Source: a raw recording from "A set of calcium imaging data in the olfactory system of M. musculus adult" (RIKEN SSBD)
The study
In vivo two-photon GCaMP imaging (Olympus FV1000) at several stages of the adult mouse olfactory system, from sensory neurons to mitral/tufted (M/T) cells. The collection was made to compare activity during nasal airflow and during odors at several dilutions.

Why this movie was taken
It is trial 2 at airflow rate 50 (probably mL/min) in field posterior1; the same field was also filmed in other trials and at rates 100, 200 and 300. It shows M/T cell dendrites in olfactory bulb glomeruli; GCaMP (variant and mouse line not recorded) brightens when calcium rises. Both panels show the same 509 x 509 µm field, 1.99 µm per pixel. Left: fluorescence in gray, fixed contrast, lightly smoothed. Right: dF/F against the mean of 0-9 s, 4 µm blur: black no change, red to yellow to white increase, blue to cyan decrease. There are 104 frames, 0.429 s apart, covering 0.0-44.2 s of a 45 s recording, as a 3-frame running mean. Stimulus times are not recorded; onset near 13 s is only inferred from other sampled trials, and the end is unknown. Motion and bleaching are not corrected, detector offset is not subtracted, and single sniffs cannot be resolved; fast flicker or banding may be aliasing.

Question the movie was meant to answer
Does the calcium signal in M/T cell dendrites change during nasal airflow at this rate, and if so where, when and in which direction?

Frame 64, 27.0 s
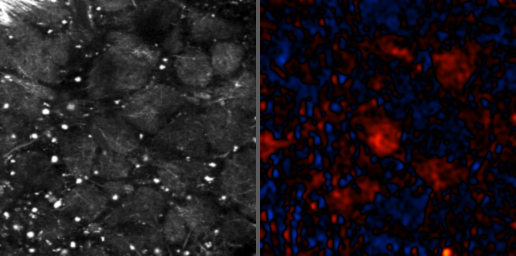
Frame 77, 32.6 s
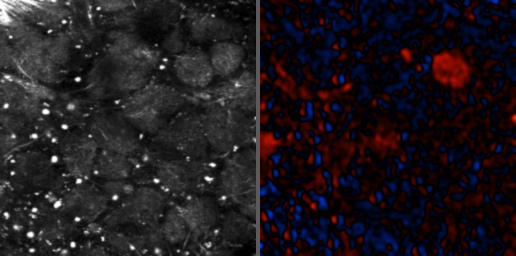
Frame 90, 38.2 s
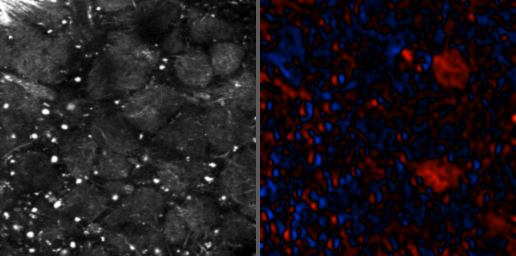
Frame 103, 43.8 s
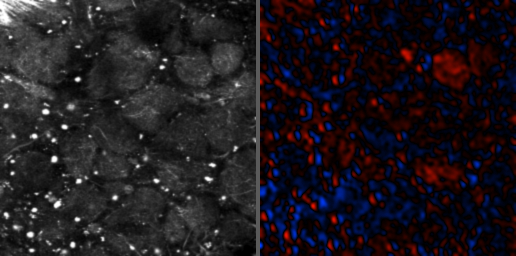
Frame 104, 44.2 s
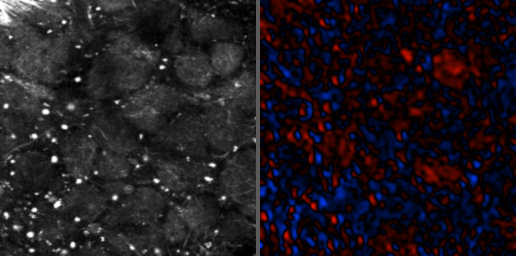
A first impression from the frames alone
Long off-response in a glomerulus that airflow barely excites. Seen in frames: the tuft rises little during the main response, gains calcium throughout its territory around 25-27 s as the common drive ends, and stays elevated to 44.2 s with brief dips, while its immediate neighbour stays almost flat. According to the notes, a small dip precedes it at 18-23 s and the rise recurs in every trial opened. Inference: release from suppression with rebound, or sensory neurons driven by the end of pressure. The duration, close to 20 s, is long for simple rebound and suggests continuing excitation or a lasting loss of inhibition. The sharp contrast with its neighbour argues against focus drift or a general state change.

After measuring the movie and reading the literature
One glomerulus brightens after airflow seems to end
In six of six recordings of one patch of mouse olfactory bulb, one glomerulus that had dimmed during the later part of a nasal airflow slowly brightened above its resting level about 2 to 4 seconds after the flow seems to stop, and stayed brighter for at least ten seconds.

What could not be tested comes first. The dataset has no trial without flow, no varied flow duration, no valve times and no sensory-axon imaging of this glomerulus. That the late rise is a response to the end of flow, and what causes it, are inferences.

What is seen is solid. Most of the glomeruli measured brighten by 100-350% at about 13 s. One, about 60 um across, brightens briefly, falls below baseline at 18-23 s, then brightens slowly and stays up. The late rise occurs in 6 of 6 movies of this one field (four at rate 50, one each at 100 and 300), at +13 to +24% for 28-34 s. Of 726 same-size discs elsewhere none is as consistently high. Core and rim rise alike, unregistered data agree, and the internal texture is preserved, so drift or focus are unlikely; z-motion was not measured directly. The running mean blurs time by about a second and cannot make a 10 s plateau; taking only every third frame leaves the result.

Several measurements cut the claim back. The onset rise is not small: it peaks near +50%, larger than the late rise, although haze supplies part of it. The dip is seen by raw fluorescence in 5 of 6 movies, and is absent at rate 300; the haze-resistant texture measure is negative in 6 of 6, one of them within noise. Duration is secure for about 10 s; by texture the signal is back near baseline at 38-44 s in 2 of 6. The neighbour is only nearly flat, and in the rate-100 movie it rises by almost as much at 28-34 s.

Half-rise comes at 25.7-27.9 s, some 2-4 s after a field-wide drop near 23.6 s that probably marks the end of flow. That is slow for sensory neurons excited by falling pressure. Release from suppression with overshoot remains the best reading, at about even odds. It is weakened because another region dips by 16-24% in all six movies without overshooting, and because trough depth does not predict the rise (r = 0.14). Returning sensory input is the main rival, and a response timed from flow onset is not excluded.

The record says nothing about this, and the probable source, Iwata et al. 2017, could not be read. The nearest paper opened, PMC3578271, reports odor OFF responses in 2% of responding glomerular regions and rebound firing in 4 of 7 inhibited cells. What is left as new is the odorless-air stimulus, the M/T dendrite signal and the length. One glomerulus in apparently one animal makes this a modest new case of a known kind.

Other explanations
1. Returning or altered sensory input after flow (ambient odor, resumed breathing, recovery of tonic OSN drive), about 25%. For: slow rise; PMC8059884 finds M/T suppression usually accompanied by reduced glutamate. Against: the overshoot is unexplained; not testable here.
2. Very delayed response timed from flow onset, about 10%. Not excluded because all trials seem to share one duration. Against: an intervening dip in most movies.
3. OSNs mechanically excited by the end of pressure, about 8%. Against: 2-4 s to half-rise, while flow onset drives the field within a frame or two, and a plateau of 10 s or more.
4. Focus shift, motion, bleaching, haemodynamics or processing, about 4%. Against: core equals rim, texture preserved, unregistered result the same, null discs lower. Left open: z-motion not measured; texture correlation falls slightly.
5. Arousal or sniffing change, about 3%. Against: whole field +2% in the main movie, same time in 6 of 6. Left open: no breathing trace, and the neighbour shows small late bumps.
Could processing have made it? The 3-frame mean blurs timing by about 1 s but cannot create a 10 s plateau. dF/F normalisation is not the cause, since the rise is measured in the gray panel. Gamma inversion and unknown offset change size, not sign or timing. Haze adds to the onset and partly fills the dip, not the late rise (dark surround +0.5 to +1.0 units against +4.5 to +8.1 in the target). The excerpt stops at 44.2 s, so the full duration is cut off.

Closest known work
Nearest: PMC3578271 (opened), mouse two-photon of juxtaglomerular cells and glomerular regions. OFF responses follow odorant offset when duration is varied; 4 of 7 odor-inhibited cells rebound above prestimulus firing; 2% of 91 responding glomerular regions OFF, 11% INHIBITED. Same: off-response, suppression then rebound, rarity. Left as new: odorless airflow instead of odor, M/T dendrite GCaMP, a plateau of 10 s or more instead of a transient. Unlike that paper, duration was not varied here.
PMC8059884 (opened): suppressive M/T calcium tracks reduced glutamate; clean-air inhalation can lower glutamate. No long airflow off-response in the passages read.
PMC3027679 (opened): odorless airflow gives rat M/T cells a respiratory rhythm; no off-response in the passages read.
PMC6397952 (opened): M/T cells selective for concentration decrements, single-sniff scale.
PMC3610170 (opened): apparent offset responses from sniff bursts in awake mice, a confound.
PMC8127944 (opened): cites rebound in tufted cells; uses a 1 s window.
PMC11908152, PMC7378796, PMC4672005 (opened): no matching off-response in the passages read.
PMC3761593 (odor afterimage) and PMC4299258 (OSN mechanosensitivity): not available, leads only.

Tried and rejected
Edge shift or drift: registered equals raw, core equals rim. Chance: 726-disc null and decorrelated frames. Rate dependence: 27-34 s means 0.23, 0.23, 0.13, 0.15 (rate 50), 0.19 (100), 0.16 (300), no trend. Trough depth predicting rebound: r = 0.14. Dip always followed by rise: rejected, 26 of 726 off-target discs dip by over 3% in at least 5 of 6 movies, and their mean late change runs from -0.013 to +0.081, none as high as the target's lowest movie (0.113). Target as the sole late riser: not fully; a 72-pixel spot at x 149, y 52 also rises by more than 6% in all six, and a lower glomerulus near x 176, y 172 has a similar mean (+0.15) but only about +0.01 in its weakest movie.

